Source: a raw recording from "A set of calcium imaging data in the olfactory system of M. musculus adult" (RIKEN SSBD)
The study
The authors use in vivo two-photon GCaMP imaging at several stages of the adult mouse olfactory system (sensory neuron cell bodies, their axon terminals in olfactory bulb glomeruli, and mitral/tufted cells) to compare activity during nasal airflow and during odors.

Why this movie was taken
It is trial 4 at airflow rate 50 (probably mL/min) in field anterior2, one of repeated trials at rates including 50, 100 and 300. It shows olfactory sensory neuron axon terminals in glomeruli of a living mouse. The GCaMP variant is not recorded. Both panels show the same 509 x 509 µm field. Left: fluorescence in gray. Right: change from the 0-9 s mean (dF/F); black no change, red to yellow to white increases (+12%, +32%, +60% or more), blue to cyan decreases (-10%, -20%). There are 104 frames, 0.429 s apart, from 0.0 to 44.2 s, each a 3-frame running mean. Stimulus times are not recorded; onset near 13 s is inferred from other sampled trials, and the end is unknown. Motion and bleaching are not corrected. Single sniffs cannot be resolved, and fast flicker or banding may be aliasing.

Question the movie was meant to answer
Does nasal airflow at this rate change calcium in the sensory axon terminals, and if so in which glomeruli and when?

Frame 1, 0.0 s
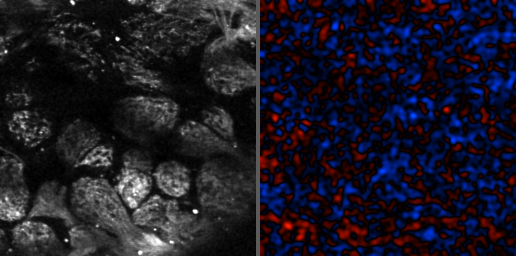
Sensory axons from the nose end here in glomeruli, the rounded, GCaMP-filled neuropils packed through the lower half of the field and at the upper right edge. Each glomerulus generally collects axons from neurons expressing the same odorant receptor. The streaky fibres in the upper field may be olfactory nerve axons on their way to their targets, but in a trial at rate 300 the same area brightens as rounded territories, so part of it is probably the loose upper neuropil of glomeruli. The bundle running between the lower glomeruli is probably incoming nerve. The dark gaps probably hold unlabelled juxtaglomerular cells and blood vessels.

When a sensory neuron fires, spikes open calcium channels in its terminals, and the calcium both triggers glutamate release onto mitral, tufted and periglomerular cells and brightens GCaMP. In other work, many olfactory sensory neurons also respond to mechanical pressure through the same cAMP cascade that detects odorants, to a degree that depends on the receptor they express, and GABA-B and dopamine D2 receptors on the terminals can reduce their calcium influx [PMC8578712]. Airflow could therefore raise calcium in some glomeruli and lower it in others.

For now the terminals show no change: dF/F is a fine mix of weak rises and falls that fills no glomerulus and crosses the dark gaps too, as expected of noise. Resting brightness differs among glomeruli, but this may reflect GCaMP level, axon density or depth as much as ongoing activity. Because this frame lies within the 0–9 s reference period, tonic firing would be hidden, and in awake mice every glomerulus has some [PMC13116878].

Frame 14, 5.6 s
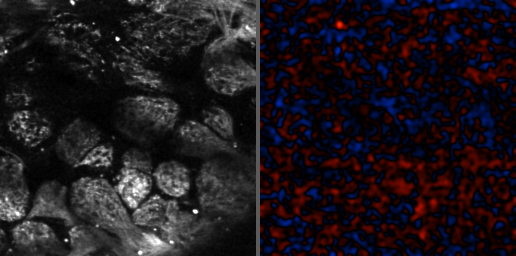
The sensory terminals still give no response: over these 5.6 s no glomerulus separates from its neighbours with a lasting calcium rise or fall, and their resting brightness and texture hold steady. The faint rise now spread across the lower glomeruli ignores their borders and runs through the gaps between them. A similar band there was negative at 2.6 s, so it is no larger than the ongoing fluctuation. Axons carrying one receptor type should brighten their glomerulus as a unit, which this does not do. The tissue barely moves sideways, by well under 0.2 µm, so sliding does not explain the bands. Small changes in depth, scan noise or weak sniff-driven input shared by many glomeruli and aliased by the slow sampling could each produce them.

The small bright point among the upper axons has dimmer patches beside it, so it may be a few axons or a strand crossing the focal plane. This steadiness gives a usable baseline: glomerular averages vary by only about 1%, so an airflow response should fill whole glomeruli and outlast these flickers.

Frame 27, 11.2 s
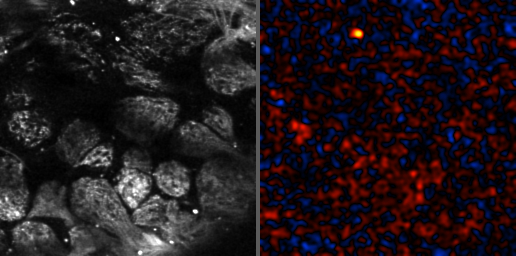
The sensory terminals still show no clear glomerular response. After bands of lower signal crossed the lower field between about 6.4 and 8.6 s, a weak rise returns by 10.3–11.2 s, but it again runs across several glomeruli and the gaps between them, much like the one at 5.6 s. Sideways movement stays too small to cause it, so a change in depth, scan noise or shared, weak input are the remaining explanations.

The glomerulus with coarse, sparse axon strands at the left edge is the one to watch. It holds a small rise beside a fall at 8.6 s, then rises in its upper part at 10.3 s and in its inner part at 11.2 s, but averages only about +3%. This shifting patch suggests strands moving through the focal plane or a few active axons more than firing of the whole axon population, but an early, weak calcium rise is not excluded.

The intense point among the upper axons is nearly absent at 10.3 s and sits apart from the 5.6 s spot. It could be calcium entry in one axon or a bright structure shifting, but it is not glomerular recruitment.

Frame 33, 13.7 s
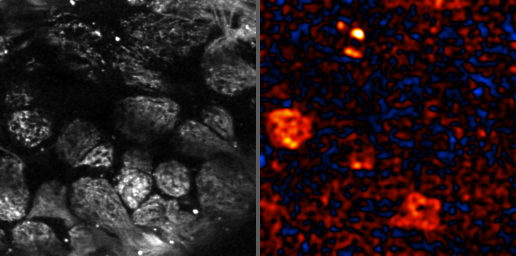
The sensory axons of two separate glomeruli have abruptly raised their calcium, the first clear recruitment in this trial. The coarse-stranded glomerulus at the left edge was near baseline at 13.3 s but is filled to its border at 13.7 s, averaging about +14%. The striated glomerulus beside the brightest one, weakly patchy before, now also rises together with its small neighbour, to about +9%. Most other glomeruli stay at baseline, so this is selective input, not tissue-wide movement. The left glomerulus crosses threshold in this same frame in three other trials at this rate, so its axons are following the airflow rather than firing spontaneously. Pressure sensitivity or trace odorant in the air could both drive this. Frame averaging probably blunts the rise.

The left glomerulus's patch at 11.2 s faded first, so it was not the start of this response. The small coarse-textured glomerulus near the centre has held a rise of about +4–5% along its lower part since 11.6 s, before the inferred onset, so that early part is probably not due to airflow.

The upper-axon point was not brief: it persists and strengthens. A second spot below it begins only now and does so in every compared trial, so it is probably a group of airflow-driven axons rather than a shifting strand.

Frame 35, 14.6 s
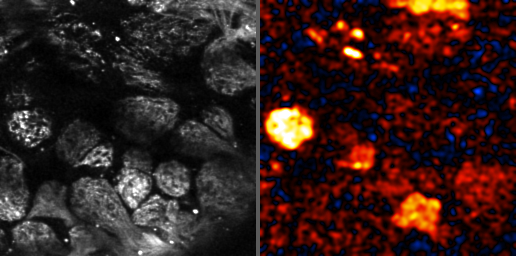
The sensory axons in the two recruited glomeruli keep raising their calcium, and more glomeruli join them. The coarse-stranded left glomerulus climbs from about +14% to +46% averaged over its area, with patches above +60%, and is visibly brighter in raw fluorescence. The striated one fills evenly to about +20%. Both keep their borders, as expected if axons of one receptor type are driven together. The frame averaging could turn a sudden step into this steady climb, so it does not show gradual recruitment.

From 14.2 s, terminals in the large, dim glomerulus at the right edge rise weakly, to about +6%, and a structure cut off by the upper edge rises strongly, to about +30%, with a fainter rise in the loose neuropil below it. Their later appearance may reflect lower sensitivity or different nasal location, or simply weak signals clearing the noise late. The small central glomerulus now fills beyond its lower part, tripling to about +15%, so airflow probably adds to its earlier rise.

Among the upper axons, the first spot weakens while the lower one climbs to about +50% and a new streak appears. The spot and the streak recur at this moment in the other trials, so they are probably airflow-driven axons.

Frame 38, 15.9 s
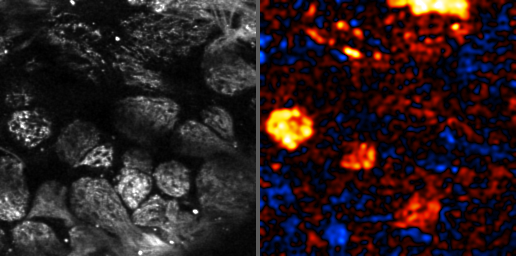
The sensory terminals in the recruited glomeruli now diverge in time course. In the coarse-stranded left glomerulus, calcium stays near its peak of about +47% until 15.0 s, then falls quickly to about +31%. The striated glomerulus falls proportionally faster, losing about half of its rise. Axons of the structure at the upper edge instead climb to about +48%, over longer than frame averaging would give a single step, and the small central glomerulus stays near its peak of about +17%. One shared decay or tissue shift would not easily produce such opposite trends, so different axon populations probably follow airflow differently. If airflow is still on, the declines could reflect adaptation of the cAMP cascade or presynaptic inhibition; fading input is equally possible.

The weak rise in the large right-edge glomerulus nearly vanishes. Its axons give the same short rise in the other trials at this rate, so this is a weak, brief airflow response, even though small decreases also spread across glomeruli and gaps. A dip begins over a dim lower glomerulus, about −4%, as in the other trials; it could be early suppression. Among the upper axons, the lower spot fades more slowly than the left glomerulus, with a small decrease beside it.

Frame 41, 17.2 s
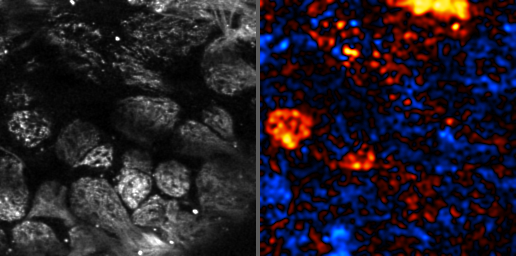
The sensory axons of the first two recruited glomeruli are losing their calcium, and those of the upper-edge structure now begin to lose some too. The coarse-stranded left glomerulus falls from about +31% to +15%. The striated one drops to about +2%. Its terminals thus gave a brief response. Receptor adaptation, presynaptic inhibition or weakening input could each end it, and slow GCaMP decay and frame averaging would stretch the fall. The upper-edge axons ease by about a third, from +48% to +34%, but stay strongly raised, so their drive or calcium clearance probably differs.

The small central glomerulus falls from its peak to about +9% and keeps a rise mainly along its lower part, the pattern it had before the inferred onset. Its peak follows airflow in the other trials as well, but part of what remains may be unrelated.

The dip over the dim lower glomerulus deepens to about −9% and extends to the lower edge. The glomerulus cut off by the left edge, the elongated one at right and the large one at upper right also fall by about 3–4%. Similar dips appear at this time in the other trials at this rate, and sideways movement is below 0.5 µm, so suppression of tonic calcium is more likely than random drift. A change in depth tied to airflow remains possible.

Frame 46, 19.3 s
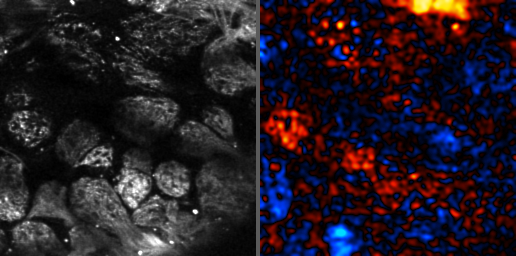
The sensory terminals are settling into a slower phase: calcium in the coarse-stranded left glomerulus drifts from about +15% to +9%, more slowly than before. A weaker, sustained input may be slowing the decline, as may slow calcium clearance or GCaMP decay. The upper-edge axons hold near +32%, so their drive probably continues. The small central glomerulus loses its lower-edge excess but keeps a more even rise of about +8%.

The decreases now look more like real suppression. The dim lower glomerulus reaches about −12%, with parts near −20%; the large one cut off by the left edge holds about −4% within its border, the elongated glomerulus at right about −4%, and the large upper-right one about −2%, while a faint rise returns across other lower glomeruli and gaps. Uniform drift or bleaching would not do this, and these same glomeruli fall at this time in the other trials. Less tonic firing or GABA-B/D2 inhibition could, but a local tissue tilt that accompanies airflow remains possible.

Among the upper axons, small rises and decreases now lie side by side. Their airflow-driven signal has faded enough that slight shifting of these strands can show.

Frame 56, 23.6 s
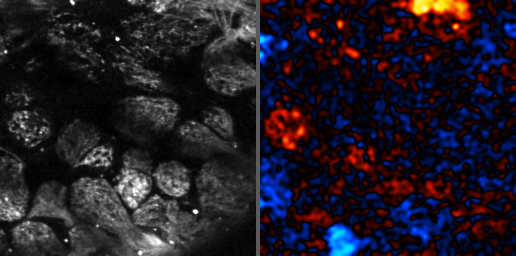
The sensory terminals have settled into a plateau, with raised and lowered calcium sitting side by side. The coarse-stranded left glomerulus stops declining and holds near +6–8%; its rise thins in the centre around 22.5 s but refills by 23.6 s. GCaMP decay alone should have kept falling over these 4 s, so weak, continuing drive to these axons is now more likely, with airflow probably still on. The upper-edge axons also hold, near +30%.

The small central glomerulus strengthens briefly to about +10% at 20.2–20.6 s, then fades to about +5%. Its course after the initial peak varies between trials, which argues against simple following of airflow.

The dim lower glomerulus deepens to its lowest level, about −16% near 22.5 s, and the large left-edge one holds near −5%. Both reach similar lows in the other trials at this rate, and the dim one falls further and sooner in a trial at 300, so airflow probably suppresses calcium there, through less tonic firing or presynaptic inhibition; an airflow-linked focal shift is less likely but not excluded. The dip in the elongated right glomerulus largely dissolves by 21.5 s and returns only patchily. Its early fall and partial return recur in the other trials, so its suppression was probably real but short.

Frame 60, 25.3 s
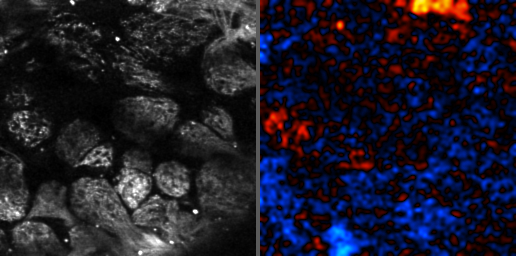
The plateau in the sensory terminals is ending. The upper-edge axons fall from about +29% to +21%, their first clear loss since 17 s. The coarse-stranded left glomerulus keeps about +6% until 24.9 s, then thins to patches along its sides. The dim lower glomerulus runs the opposite way, recovering from about −15% to −12%. A rise and a dip relaxing together suggest that airflow is stopping, which removes drive from one axon population and releases another from suppression. In a trial at rate 300, the excited glomeruli collapse between 23.6 and 25.3 s, which places the end of airflow near 24 s, about 10 s after its start.

At the same moment, weak decreases spread over many lower glomeruli and the gaps between them. That spread ignores glomerular borders, as the early bands did, so a shared fluctuation may exaggerate the left glomerulus's loss. The small central glomerulus shrinks back toward its lower-edge rise, again resembling its pattern before the inferred onset.

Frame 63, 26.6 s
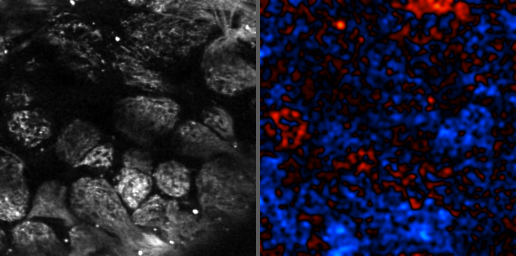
The axons of the upper-edge structure rapidly lose the calcium they had held for some 10 s: their rise falls from about +21% at 25.3 s to +8% at 26.6 s, step by step in each frame. They fall at this time in every compared trial, so their drive has probably dropped because airflow stopped, rather than through adaptation or a chance focal shift. The coarse-stranded left glomerulus has little left to lose: its terminals ease to about +3%, mostly around the rim. The small central glomerulus keeps a weak rise of about +3%.

A decrease of about −5% builds across the elongated right glomerulus and its small neighbour, while another of about −4% covers the striated glomerulus's lower part and adjacent neuropil. The striated dip recurs in the other trials at this rate, so its axons, excited at onset, probably drop below their resting calcium once airflow ends. The elongated dip is larger here than in the other trials, so it is less certain. The dim lower glomerulus continues to recover, from about −12% to −9%.

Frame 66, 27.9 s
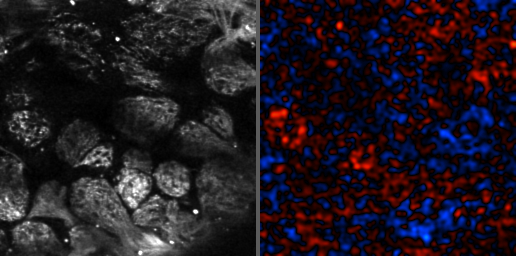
The upper-edge axons finish losing their calcium: their rise falls from about +8% to near baseline by 27.5 s. The dim lower glomerulus also returns from about −9% to a patchy mix around baseline. This near-simultaneous end of a rise and a dip occurs at the same time in the other trials at this rate, so airflow has probably stopped, removing excitation from one axon population and releasing another from suppression. A weak general rise spreads across the lower glomeruli and gaps, and the mild dip at the left edge softens too, so a shared fluctuation may add a little to the recovery.

The coarse-stranded left glomerulus still holds about +4%, so a few of its axons may retain drive or clear calcium slowly. The small central glomerulus again rises mainly along its lower part. The dip in the elongated right glomerulus weakens, while decreases near the striated glomerulus persist. The axons of the large upper-right glomerulus begin to raise their calcium, from baseline at 27.0 s to about +3%, still patchy and strongest along the lower-left border. It starts within a second of this time in the other trials at this rate, so it is probably a real, late recruitment linked to the end of airflow.

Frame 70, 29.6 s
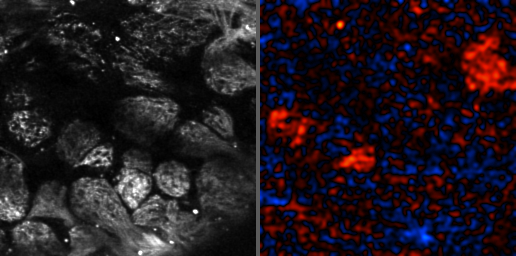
The sensory axons of the large upper-right glomerulus are now raising their calcium together, a late recruitment. The rise spreads from its lower-left part at 28.3 s, fills most of the glomerulus by 28.8 s and averages about +8% by 29.6 s. It keeps to the glomerulus while the weak general rise below fades, which favours receptor-specific input over field-wide drift. It follows the upper-edge axons' loss of calcium, and it follows it in the same way in the other trials at rate 50, more weakly in one at 100 and not at all in one at 300. These terminals are therefore probably responding to the end of a weak airflow, not firing spontaneously. They sat 1–3% below baseline during airflow, so release from suppression is possible, but a rebound would not by itself explain so slow a rise; odorant or natural airflow reaching these neurons late could also do this.

The small central glomerulus strengthens to about +10% and fills more evenly, as in the other rate-50 trials, while the coarse-stranded left one holds only about +5%. The dip in the elongated right glomerulus dissolves, and the decrease near the striated glomerulus shrinks to a spot beside the axon bundle, suggesting recovery.

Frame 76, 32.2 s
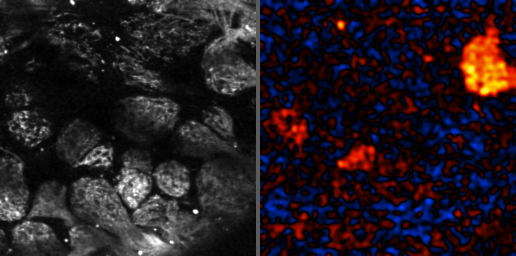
The sensory axons of the large upper-right glomerulus keep raising their calcium, from about +8% to +20% averaged over its area, with the strongest rise in the lower part and a narrow extension toward the nerve fibres converging above. Raised calcium in both terminals and probable incoming axons fits a firing population, and the sharp border beside quiet neuropil makes a focal shift unlikely. The climb, under way since about 28 s, is steepest around 30–31.7 s and then slows a little. It outlasts the 1.3 s averaging, so it is truly gradual: input probably builds or calcium accumulates over successive sniffs. The other trials at this rate climb at almost the same pace, which argues against spontaneous firing; late odorant, returning natural airflow and release from inhibition remain possible.

The other glomeruli do not follow. The coarse-stranded left one holds only about +5%, in patches, while the small central one holds near +9%. At the tip of the small glomerulus at right, a spot and short tail appear at 30.0 s and fade by 32.2 s, perhaps a few axons or a shifting strand. The decrease beside the axon bundle disperses.

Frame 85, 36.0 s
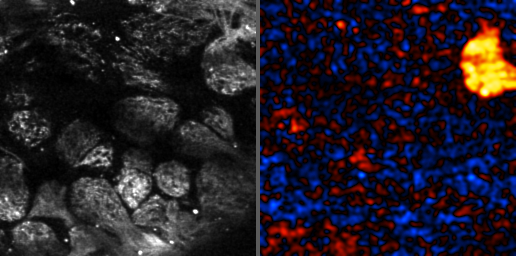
The sensory axons of the large upper-right glomerulus are approaching their peak, some 8 s after their rise began. Their calcium goes from about +20% to +26% by 33.9 s, stays there until 35.2 s, then reads about +31% at 36.0 s. The rise also evens out across the neuropil, so most axons of this population are probably engaged. The gain has slowed since 31 s, as expected if calcium entry is approaching balance with clearance under continuing input; a single brief burst would probably have begun to decay. The last step is uncertain because the recording starts to repeat one image here. Broad decreases spread over other glomeruli and gaps from about 34.3 s while this glomerulus stays high, so tissue-wide drift cannot explain it. Airflow's end sets its timing across trials, but what drives the axons remains open.

The coarse-stranded left glomerulus breaks into a few patches by 34.8–36.0 s, averaging about +2%, so the long tail of its airflow response is ending. The small central glomerulus holds near +8% until 35.2 s, then shrinks to about +5%. The spreading decreases ignore borders, so a shared fluctuation may exaggerate both losses, and they are not evidence of suppression.

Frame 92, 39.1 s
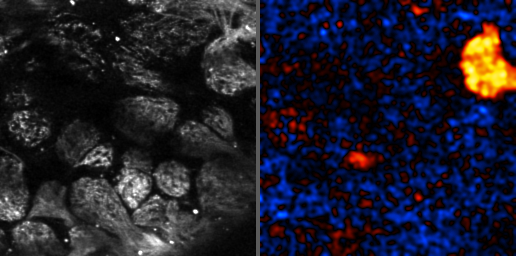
The sensory axons of the large upper-right glomerulus pass their peak: their calcium reads about +34% near 36.5–37.3 s and has eased to +28% by 38.6–39.1 s. The peak is poorly sampled, because the recording repeats one image over about 36–38 s, but the other trials at this rate also peak between 35 and 40 s. Calcium entry now probably balances clearance at a slightly lower level, as input weakens or adapts, although GCaMP near its ceiling could hide a sharper peak. This population declines far more slowly than the left glomerulus, which eased within about 2 s of recruitment, so its input probably lasts longer or adapts less.

The small central glomerulus regains its rise from about 37.8 s and fills more evenly by 38.2–38.6 s, to about +9%. It holds this while weak decreases spread across glomeruli and gaps, so its terminals probably are active, again waxing and waning on their own schedule. The coarse-stranded left glomerulus keeps only faint patches near +1–2%, consistent with a response over or nearly so.

The field-wide decreases ignore borders, so a shared fluctuation, depth change or bleaching explains them better than suppression.

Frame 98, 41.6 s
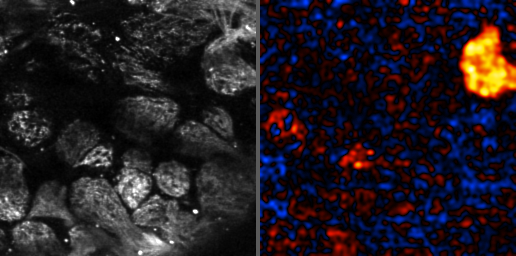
The sensory axons of the large upper-right glomerulus hold their calcium near +27–28%, steady for about 3 s below their earlier peak. Without further decline over this stretch, continuing input balanced by clearance remains likelier than the tail of one burst, although slow clearance could also flatten it.

The coarse-stranded left glomerulus shows a broken ring of weak patches by 41.2–41.6 s, but its average stays near +2–3%. Its strands have shifted by about 0.4 µm since the start, enough to create patches of this size without calcium, so renewed firing is not supported. The field-wide decreases lift over the same seconds, and that reversal argues against bleaching as their main cause, since bleaching would not recover so quickly.

The small central glomerulus keeps a rise of about +7%, redistributed from one core into several patches. The large left-edge glomerulus is again mildly lowered, by about 2–5%. It had returned to baseline by 33–35 s and this later dip does not recur reliably in other trials, so it is not a continuation of its dip during airflow.

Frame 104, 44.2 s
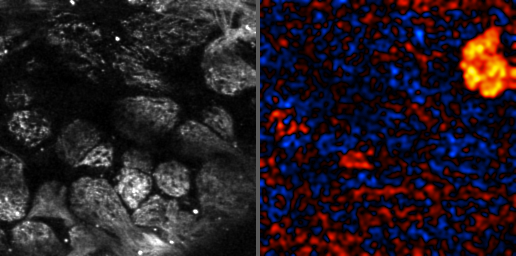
The sensory axons of the large upper-right glomerulus are starting to lose calcium. Their rise eases from about +28% to +21%, beginning near 42 s, and becomes patchier while a weak rise spreads over the lower field, so drift does not easily explain it. Two of three repeat trials at this rate also decline clearly by now, so input is probably weakening or adapting, but the recording ends long before the response is over.

The small central glomerulus keeps about +6%, its bright spots giving way to a more even core. The coarse-stranded left one retains only a broken rim, averaging about +2%. The large left-edge glomerulus returns to baseline as the border-crossing rise spreads, so its late dip was probably a shared fluctuation.

Over the trial, the prompt, selective rises near 13–14 s best fit airflow-driven input to a few receptor populations, and the dim lower glomerulus's dip fits suppression by the same airflow. The upper-right response is the longest and begins about 3 s after airflow's probable end. It repeats across trials at this rate, so it is tied to the stimulus even though its mechanism is unknown.

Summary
Olfactory sensory neurons send axons from the nose into glomeruli, generally one receptor type in each. Spikes there open calcium channels, driving transmitter release and brightening GCaMP. Until about 13.3 s no glomerulus responded clearly, apart from a small central one that began a partial rise at 11.6 s. At 13.7 s the axons of two separate glomeruli raised their calcium abruptly. Averaged over its area, the coarse-stranded left one reached about +47%, then eased to +6–8% by 20 s; the striated one peaked near +20% and was near baseline by 17.2 s. The small central glomerulus peaked near +17%. Axons at the upper edge rose from 14.2 s to about +48%, held near +30%, and returned to baseline between 24 and 27.5 s. A dim lower glomerulus fell to about −16% near 22.5 s and recovered over those same seconds, probably real suppression. From about 27.5 s the large upper-right glomerulus climbed slowly to about +30–34% near 37 s, then eased to +21% by the end. Displayed dF/F keeps the detector offset, so these sizes are probably underestimates.

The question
Yes. At this rate airflow raises calcium in a few axon populations within about a second of 13.7 s: the left, striated and upper-edge structures strongly, the small central one moderately and a large right-edge one weakly and briefly. It lowers calcium in the dim lower glomerulus, and slightly in several others. Most glomeruli barely change. The same glomeruli rise and fall at the same times in three other trials at rate 50, so chance activity or random movement cannot explain the pattern. A trial at 300 gives stronger, longer responses in more glomeruli, and its collapse near 24 s indicates that airflow lasts about 10 s. The single trial at 100 examined was not intermediate: the left and striated responses were weaker than at 50. The data have no logged stimulus times and no no-flow control, and cannot separate pressure from trace odorant.

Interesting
1. The upper-right axons began a gradual, lasting rise about 3 s after airflow's probable end. It recurs in all four rate-50 trials, is weaker in one at 100 and is absent in one at 300. I am confident that it is linked to the stimulus, not of its cause: an offset response, release from suppression, late odorant or returning natural airflow. Varied flow durations would show whether it tracks offset; GABA-B and D2 blockers would test inhibition.

2. Recruited populations differed in time course, and the difference repeats across trials: brief (striated), peak then weak tail (left), and sustained (upper edge). At rate 300 the striated and left responses last throughout airflow, so drive strength matters. Receptor adaptation, presynaptic inhibition or nasal location could set the rest. Simultaneous imaging of cell bodies would help separate nasal from bulbar causes.

3. The dim lower glomerulus dipped during airflow in every compared trial, more deeply at 300. Airflow probably suppresses tonic calcium there; other work shows that glomeruli have ongoing resting activity that could be lowered [PMC13116878]. My confidence is fair: sideways movement is too small to cause it, but an airflow-linked change in depth is not excluded. A calcium-insensitive reference dye would settle that; inhibitory blockers would then test the mechanism.

